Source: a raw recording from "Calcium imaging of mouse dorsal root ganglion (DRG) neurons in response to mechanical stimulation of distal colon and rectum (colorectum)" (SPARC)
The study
The authors record sensory neurons in whole ganglia still connected to the colorectum ex vivo, to see which respond to mechanical and chemical stimulation of the gut and where they lie across thoracolumbar and lumbosacral DRGs.

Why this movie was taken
It is one of many routine recordings, not chosen for its content, and may be uneventful. It shows the T12 DRG of mouse 20200923 (saline group; sex and age not given). VGLUT2 neurons express GCaMP6f (brighter when calcium rises); widefield. The file name indicates graded colorectal distension, 15 to 60 mmHg; onset times are not recorded. 'Lyr3' probably means a focal layer. Left: fluorescence as deposited, reduced in size. Right: the same field, aligned, showing each spot's rise over baseline relative to its surroundings (black none, white 5%), lightly smoothed; it hides field-wide changes, and focus shifts, movement or debris can light it up. Rings or crescents during shifts are probably dust. The 175 frames are one in 7 of 1225, so brief events may be missed. No time stamps (complete recordings of this series last about 30 to 35 s); scale unknown.

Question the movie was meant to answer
Do any neurons in this ganglion change their calcium signal during colorectal distension, and if so, which, when and where?

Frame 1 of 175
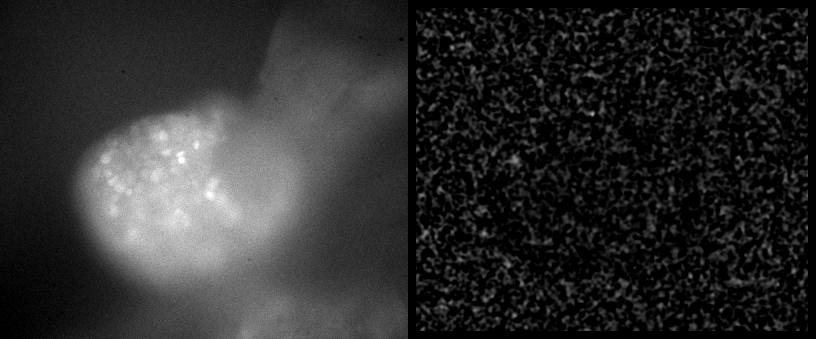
This T12 dorsal root ganglion houses the cell bodies of sensory neurons, a minority of which are known to reach the colorectum through splanchnic nerves. These neurons are pseudounipolar: stretch of the gut wall opens mechanosensitive channels in their endings, and spikes travel along the axon past the soma toward the spinal cord. A spike invading the soma opens voltage-gated calcium channels, so GCaMP6f in the VGLUT2 neurons should brighten within a fraction of a second; in mouse DRG somata it then takes 1 to 2 s to return to baseline [PMC6513768]. Graded distension from 15 to 60 mmHg therefore asks which somata receive colonic input, and whether they have low or high thresholds.

At the start, the ganglion appears quiet. Round somata crowd the side away from the tissue that joins the ganglion, probably nerve or root, while the adjoining part is smoother, probably fibres or cells out of focus. A few somata are much brighter than their neighbours, but resting brightness also reflects GCaMP6f level, depth and cell health, so it does not show firing. The map of rises over baseline is grainy inside and outside the ganglion, and its one soma-related spot, about 2% over a bright soma at the free end, could be residual calcium or a slight displacement of that bright cell. No neuron is convincingly active yet, and a calcium rise shared by the whole ganglion would be hidden in that map.

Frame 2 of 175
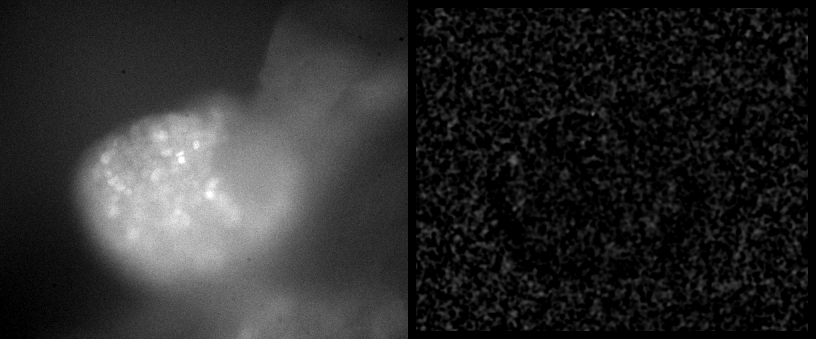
The ganglion stays essentially quiet over these roughly 0.2 s (estimated from the usual recording length), and no soma shows the fresh rise that an invading spike should produce. GCaMP6f would have had time to begin brightening, so any colonic afferents among these cells are probably silent, or firing too weakly to detect here.

The faint spot on the bright soma at the free end persists without growing. It could be calcium left from earlier firing, but a slight displacement of a bright cell would look the same. Displacement is the more likely reading, because a thin arc now follows the ganglion's upper border, where a small shift or focus change would light up an edge and several neurons firing together would not be expected to trace one. Neither signal shows that distension has begun.

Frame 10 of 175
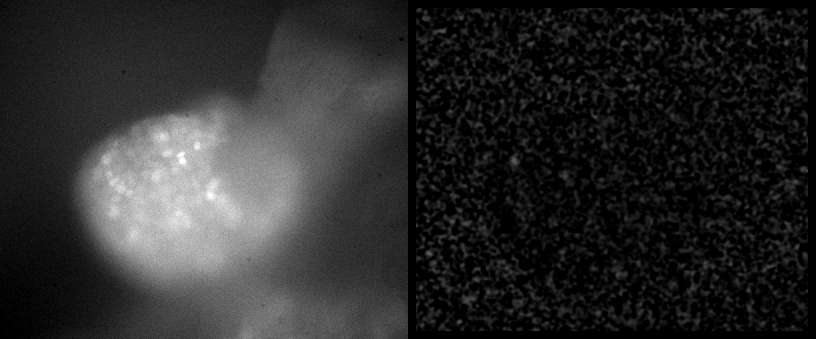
The ganglion stays quiet for roughly another 1.5 s (estimated), and no soma shows a clear new calcium rise. A burst of colonic spikes should load a soma quickly and leave a fading tail that outlasts these sampling gaps, so a strong response is unlikely to have been missed here. Either the colon is not yet being stretched, or none of the neurons in focus receives enough of that input to be detected.

The faint signal on the bright soma at the free end persists, elongating and then becoming compact, with no sharp rise or steady decay. The border arc meanwhile fades, which fits a small shift settling. Because the soma's signal outlasts the arc, the displacement I favoured for both now explains that cell less well. Slightly raised calcium or low-rate ongoing firing is possible, but so is a small remaining focus offset, and at this strength it does not identify a distension-responsive neuron.

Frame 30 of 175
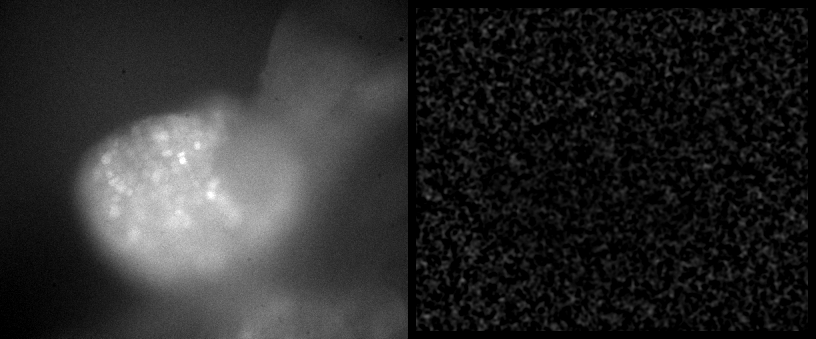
The ganglion remains quiet for about another 3.5 to 4 s (estimated), and no soma in focus shows a calcium rise. The one candidate, the bright soma at the free end, keeps a faint signal that weakens only slightly and unevenly, from a little over 1% to just under 1%, and is still recognisable at the end. Single spikes in mouse DRG somata are cleared from the GCaMP6f signal within 1 to 2 s [PMC6513768], so pumps removing calcium from earlier firing should have finished by now. Continuous low-rate spiking could hold such a level, but so could slow drift or uneven bleaching of a bright cell, which needs no firing and fits the lack of any separate transient. The cell is not an identified responder.

Any colonic afferents here are probably unstimulated or below threshold. Sparse responses would not be surprising: in other mouse work, wall-stretch-sensitive muscular afferents are relatively rare in the splanchnic pathway, and mesenteric endings occur only there [PMC6288476]. Without onset times, this silence cannot distinguish a resting colon from early, low-pressure distension.

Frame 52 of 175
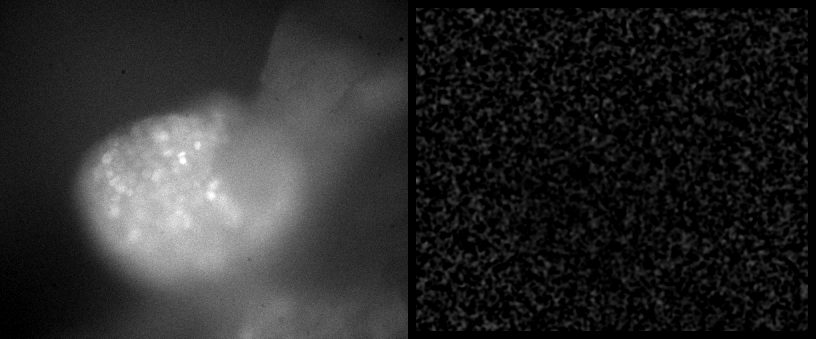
The ganglion stays quiet for about another 4 s (estimated), roughly 10 s into the recording, and no soma shows a sustained calcium rise. The faint signal on the bright soma at the free end sinks unevenly toward the grain without a transient. So slow a decline is more like drift or bleaching of a bright cell than calcium clearance after a burst. A small bright soma inside the upper border lights weakly for a fraction of a second late in the interval, too briefly and too close to the noise to count as firing.

Two tiny specks now lie at and just inside the upper border. Both coincide with small dark specks fixed in the fluorescence image, and neither has a soma's outline or the rise and decay of a calcium transient. Dust on the optics, shifted slightly against the tissue, is therefore a better explanation than a neuron starting to fire.

Stretch-sensitive afferents often keep firing while the gut wall is held distended, so repeated spikes should have built up calcium in a responding soma. Either pressure has not yet recruited such cells, or few lie in this focal layer. Isolated spikes could still go unseen, because out-of-focus fluorescence dilutes small rises.

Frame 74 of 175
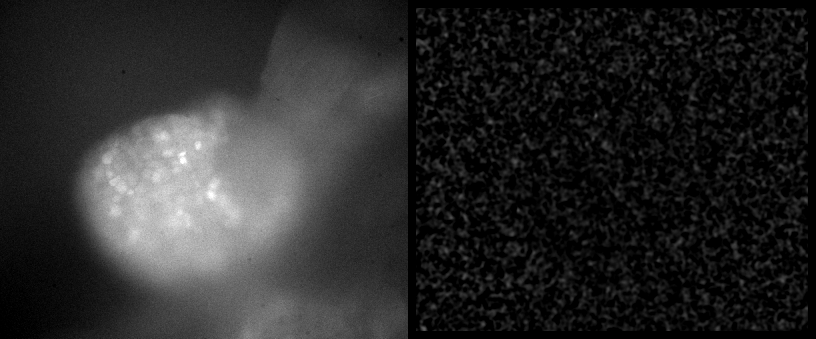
The ganglion stays mostly quiet for about another 4 s (estimated), but one small bright soma just inside the upper border begins to show a weak patch. It stands out about halfway through, at roughly 1% over baseline, and then stays slightly raised to the end. A low rate of spikes could hold calcium at such a level, but single spikes in mouse DRG somata usually exceed 3% [PMC6513768], so firing in a soma this sharply in focus should look stronger. A slight displacement of a bright cell remains at least as likely. The bright soma at the free end also lights faintly for a moment at the very end. The other bright somata keep their resting appearance.

The two border specks flicker at the dark fixed specks, smaller than a soma and without building up, which supports the dust reading.

This near-silence also argues against much spontaneous firing in these cells. Intact sensory neurons mostly fire only when their endings are driven, so a quiet baseline would be expected if the colon is relaxed or its pressure is below threshold.

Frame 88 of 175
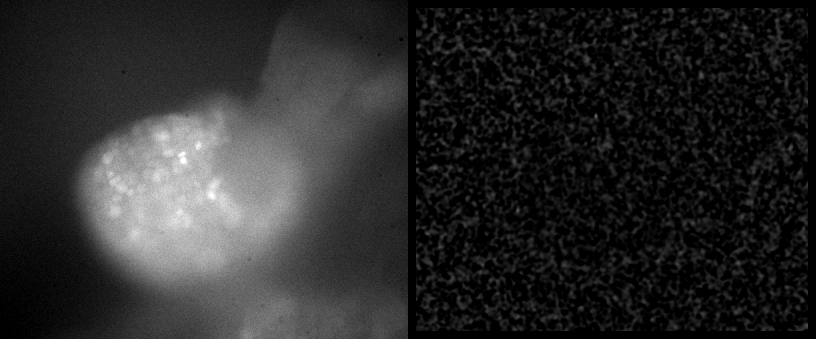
The small bright soma just inside the upper border stays weakly raised for another 2.5 to 3 s (estimated), taking the ganglion about halfway through the recording, while no other soma shows a sustained rise. Its patch is strongest toward the end of the interval, a little over 1%, and does not build further. A few spikes invading that soma could raise its calcium slightly, and low-rate firing could hold it there. Sustained stretch-driven firing should build up a stronger signal, though, and a slight displacement or focus change of a bright cell could do the same, so this cell is one to watch rather than an identified colonic afferent.

The outer and inner border specks keep flickering at their fixed points beside it. They are narrower than a soma and separate from this patch, so they remain dust rather than neurons. The brief signal on the bright soma at the free end fades within about half a second, then begins to return weakly at the very end, without a clear transient.

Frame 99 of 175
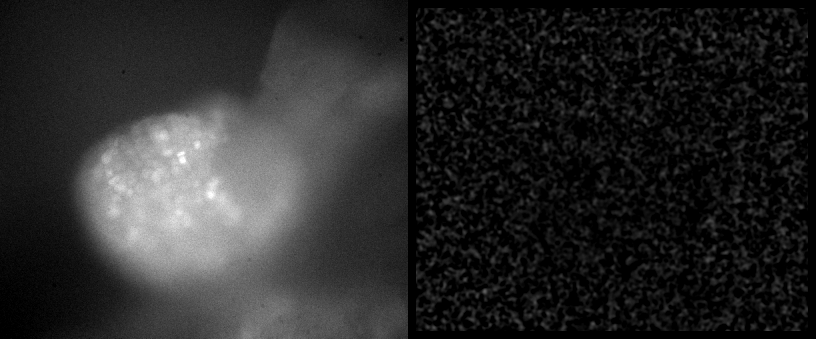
The ganglion stays quiet for about another 2 s (estimated), and the small bright soma just inside the upper border shows no calcium build-up. Its faint patch sinks into the background, while the cell keeps its resting appearance. A few spikes followed by calcium clearance could leave such a fade, but a stretch-sensitive afferent firing through a held distension should have kept its calcium raised, so this cell is now a weaker candidate. The bright soma at the free end flickers weakly again, under 1%, and subsides. A faint patch beside the smoother tissue also lights for less than a second and sinks back. None of these has the fast rise and decay of a strong transient. The border speck dwindles and is gone by the end, as shifting dust would.

Just past halfway, no in-focus soma has shown sustained, stretch-like firing. If pressure has already risen, colonic afferents are probably sparse or absent among these cells, or have higher thresholds. Without a pressure record, a still-relaxed colon remains equally possible.

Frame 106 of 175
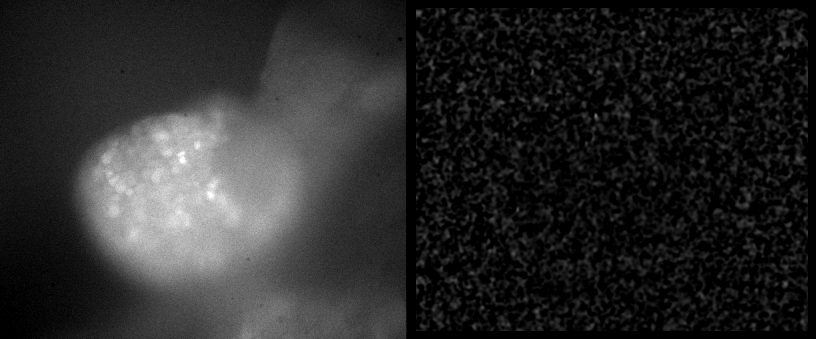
The ganglion stays quiet for a little over another second (estimated), about 20 s into the recording, and no soma shows a clear calcium transient. The bright soma at the free end flickers weakly. The small one just inside the upper border stays near background until a slight flicker at the very end. The patch beside the smoother tissue becomes faintly visible again in the last few sampled frames, too weak and too new to tell firing from a change in focus.

A tiny spot appears near the upper border at the end, faint at first and then brighter, at the same fixed dark speck as before. Calcium entering through the membrane of a firing soma should light most of the cell, and this spot is narrower than a soma. Dust moving against the tissue is the likely cause, which suggests that the ganglion is starting to shift.

So far, no in-focus neuron can be called distension-responsive, and without pressure times the silence cannot be tied to any distension step.

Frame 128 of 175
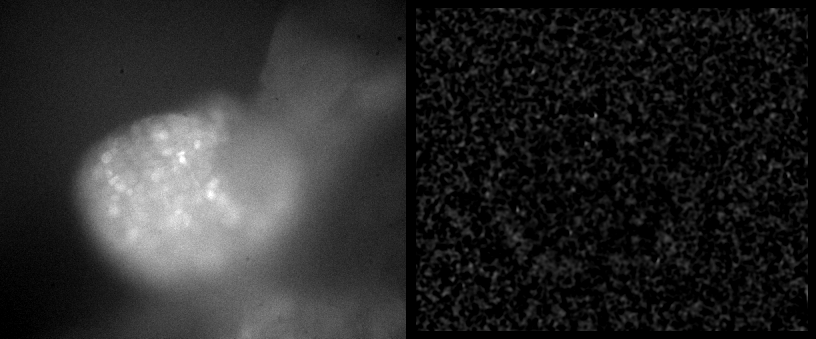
The ganglion's neurons still show no clear spike-driven transient over about another 4 s (estimated), but the ganglion itself has probably shifted or changed focus slightly. A faint, broad band waxes and wanes along its lower rim, spanning more than any one soma, where drift would alter blurred edge fluorescence. Gut movement, including distension, could tug the attached tissue, but so could bath flow, so this does not time the stimulus. The narrow points at the upper border, outside the ganglion and over a soma toward the lower free side all coincide with fixed dark specks, so dust displaced relative to the tissue explains them better than calcium. The signal of the bright soma at the free end fades out as the tissue moves.

One patch differs from the dust. Where the upper part of the soma cluster meets the smoother tissue, a diffuse patch stays raised throughout, by under 1% on average. Slow firing in a blurred soma below focus could do this, but it strengthens together with the shift, so a changed focus of that tissue is at least as likely. No colonic responder is identified.

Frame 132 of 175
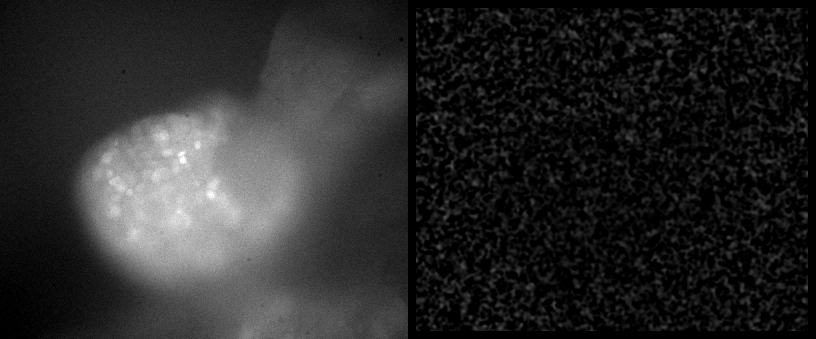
The ganglion's neurons show no new calcium rise for a little under another second (estimated), and what fades is probably a small shift of the tissue settling. The narrow points inside and outside the ganglion dim almost together, mostly within one or two sampled frames, and the faint band along the lower rim sinks into the background over about the same time. Neurons clearing calcium after separate bursts would not be expected to fade in step with points outside the ganglion, so this strengthens the dust-and-displacement reading. The point over the soma toward the lower free side disappears with the others, which removes most of the reason to suspect that cell.

The diffuse patch beside the smoother tissue does not fade with them. That sets it apart from the dust and leaves weak firing in a blurred soma possible, though a lasting change of focus there would also persist. The brighter somata keep their resting appearance. If gut movement caused the shift, it recruited no clear response in this focal layer, but bath flow or stage drift could have moved the tissue just as well.

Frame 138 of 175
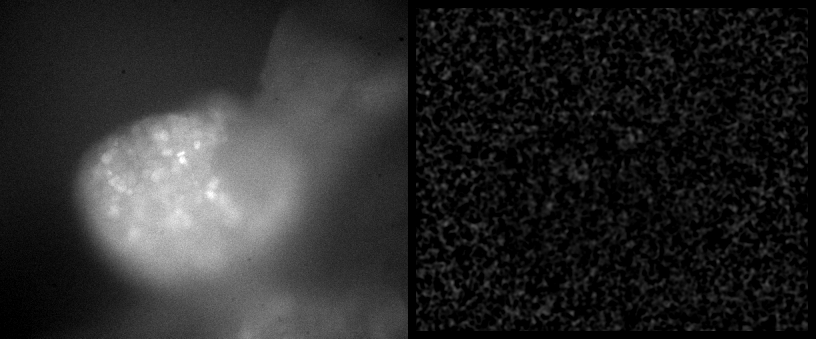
One neuron may be showing a weak, lasting calcium rise over this second or so (estimated), but the ganglion still has no clear responder. The soma-sized patch where the upper part of the soma cluster meets the smoother tissue holds at about 1%, briefly looking more compact about 0.4 s in. Its persistence sets it apart from the narrow dust points, which dimmed when the tissue settled. Low-rate spiking, with each spike adding calcium before the last is cleared, could hold such a plateau, and a soma below focus would look this diffuse and weak.

The patch neither builds steadily nor fills a clear cell outline, however, and the somata around it keep their resting appearance. A second, equally faint patch emerges in the middle of the soma cluster at the end. It could mean another weakly active cell, but also that a slight focus change is altering several blurred cells. A continued rise or a smooth decay at one spot would favour firing.

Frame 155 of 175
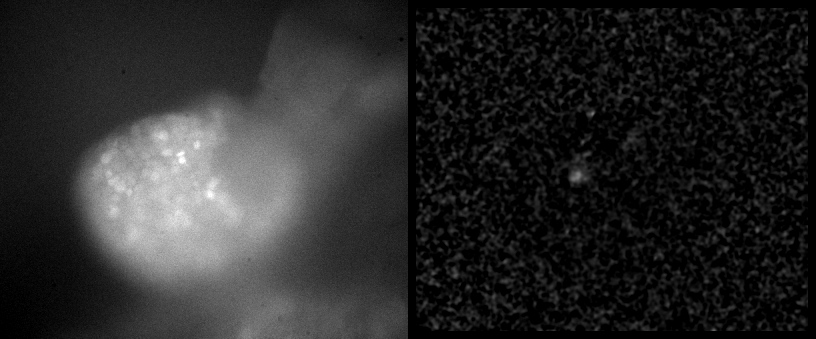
One neuron in the middle of the soma cluster may now be accumulating calcium, and it is the best candidate responder so far. The second patch from the last note, rather than the first one I favoured, is the one that builds. It is weak early on, becomes distinct about halfway through these 3 s or so (estimated), then brightens into a compact spot that holds its place and reaches a little over 2%. In mouse DRG somata, GCaMP6f returns to baseline 1 to 2 s after a spike and sums above about 0.5 Hz [PMC6513768], so a single burst should jump and a steady spike rate should level off within a few seconds. A climb this long fits a firing rate that keeps rising, as in an afferent whose endings are stretched progressively harder.

The rise is barely visible in the raw fluorescence, perhaps because the soma lies below focus. Neighbouring somata keep their appearance, and a focus change or shift that fits them predicts almost no change at this spot, which favours calcium over movement. The dust point near the upper border also returns from early in the interval, however, so some tissue shift continues. The patch beside the smoother tissue stays weak. Without pressure times, the link to distension is unproven.

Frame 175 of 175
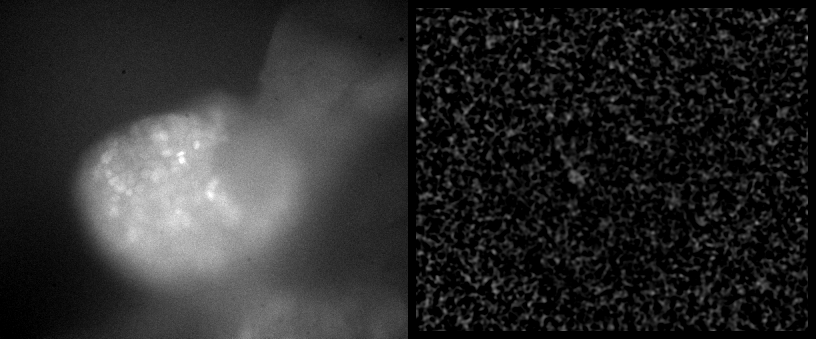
The neuron in the middle of the soma cluster may keep firing for most of these last 4 s or so (estimated), because its signal stops climbing and holds at just under 3%. The soma-sized patch stays in place for about 2 s, then weakens slightly but remains clearly raised. A single burst should have left a steadily fading GCaMP6f signal, so the plateau fits continuing spikes whose calcium entry roughly balances clearance. The slight weakening could mean adapting firing or falling pressure. Its sharper drop in the last map is not seen in the fluorescence itself, and the map turns grainier even outside the ganglion.

The patch beside the smoother tissue stays raised and becomes more distinct late on, at about 1.4%, without falling when the main patch does. A second weakly active cell remains possible, but so steady a drift also fits a slow focus change. The border point is dust.

Overall, one soma is a candidate responder, late in the recording and by only a few percent. A blurred cell slowly moving into focus is not excluded, and without pressure times it remains a candidate colonic afferent.

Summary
Colonic sensory neurons have their endings in the gut wall and their somata in the ganglion. Stretch makes the endings fire, and spikes passing the soma let in calcium that GCaMP6f reports. Over an estimated 30 to 35 s, this T12 ganglion was mostly quiet. For roughly the first 25 s (frames 1 to 132), no soma showed a convincing transient. A weak signal on a bright soma at the free end, about 2% at first, declined slowly and unevenly and vanished around frame 124. A small bright soma inside the upper border was raised by about 1% from about frame 63 to 89 and then faded. Both changes are small, in bright cells, and could be drift. The narrow flickers at the border and over a soma toward the lower free side coincide with fixed dark specks, so they are dust. The tissue shifted slightly around frames 106 to 132 (about 20 to 25 s).

From about frame 130 to 138 (25 to 26 s), a soma-sized patch in the middle of the cluster emerged. It climbed over about 5 s to just under 3%, held for about 2 s, then weakened slightly, and was still clearly raised at the end. Repeated spikes adding calcium faster than it was cleared could explain this. A uniform focus change or shift does not, because it predicts almost no change there, but a blurred cell moving into focus by itself is not excluded. A weaker patch beside the smoother tissue was raised from about frame 104 to the end, without a clear onset.

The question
The movie answers this only partly. One neuron, in the middle of the soma cluster, may have raised its calcium late: it was absent in frames 1, 30 and 99, emerged around frames 130 to 138, was strong by 155 and only slightly weaker at 175. A second soma beside the smoother tissue is only a possibility. No other in-focus neuron showed a convincing sustained rise.

The movie does not show that distension caused the rise, because pressure times are missing and the change is small and follows a tissue shift. Its shape is also unusual. In an L6 recording of this series (probably distension, zymosan group), some neurons jumped by 5 to 9% within about a second and fell back, some of them repeatedly. In a recording of another layer of this same T12 ganglion, a different soma-sized patch also climbed slowly to about 4% over the same late part of the recording, which could mean a late pressure step or a recurring drift. The silence elsewhere does not prove those cells lack colonic input: brief events between sampled frames and cells out of focus could be missed. A rise shared by the whole ganglion is hidden in the map, but the fluorescence itself only sank slowly by about 3%, with no shared rise above about 0.5%.

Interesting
1. The candidate neuron's signal climbed for about 5 s and then held, instead of jumping and decaying. GCaMP6f in mouse DRG somata clears within 1 to 2 s [PMC6513768], so a steady spike rate should have levelled off sooner. A slowly rising rate, as in a slowly adapting or high-threshold afferent under growing stretch, would fit. My confidence is low to moderate. Repeating timed pressure steps, with full-rate traces from this soma and from nearby tissue, would separate firing from drift. Blocking spikes with lidocaine should abolish a true response.

2. The second patch, beside the smoother tissue, was raised well before the main one and kept strengthening slowly to the end, about 1.4% at most. Two afferents with different thresholds could share the stimulus, or the tissue shift could have brought a blurred cell closer to focus. My confidence that it is firing is low. Confocal or multi-plane imaging during repeated distension would show whether each patch belongs to a soma.

3. The brightest resting somata, near the middle of the cluster, changed by well under 1% throughout. They may simply express more GCaMP6f, or hold raised calcium after damage. Parts of them reach the display's ceiling, so a small rise could be understated. I am fairly sure that they gave no large response here, but not of the cause. Nerve stimulation or high potassium would test whether they are healthy and able to respond, and retrograde tracing from the colon would show whether they project there.

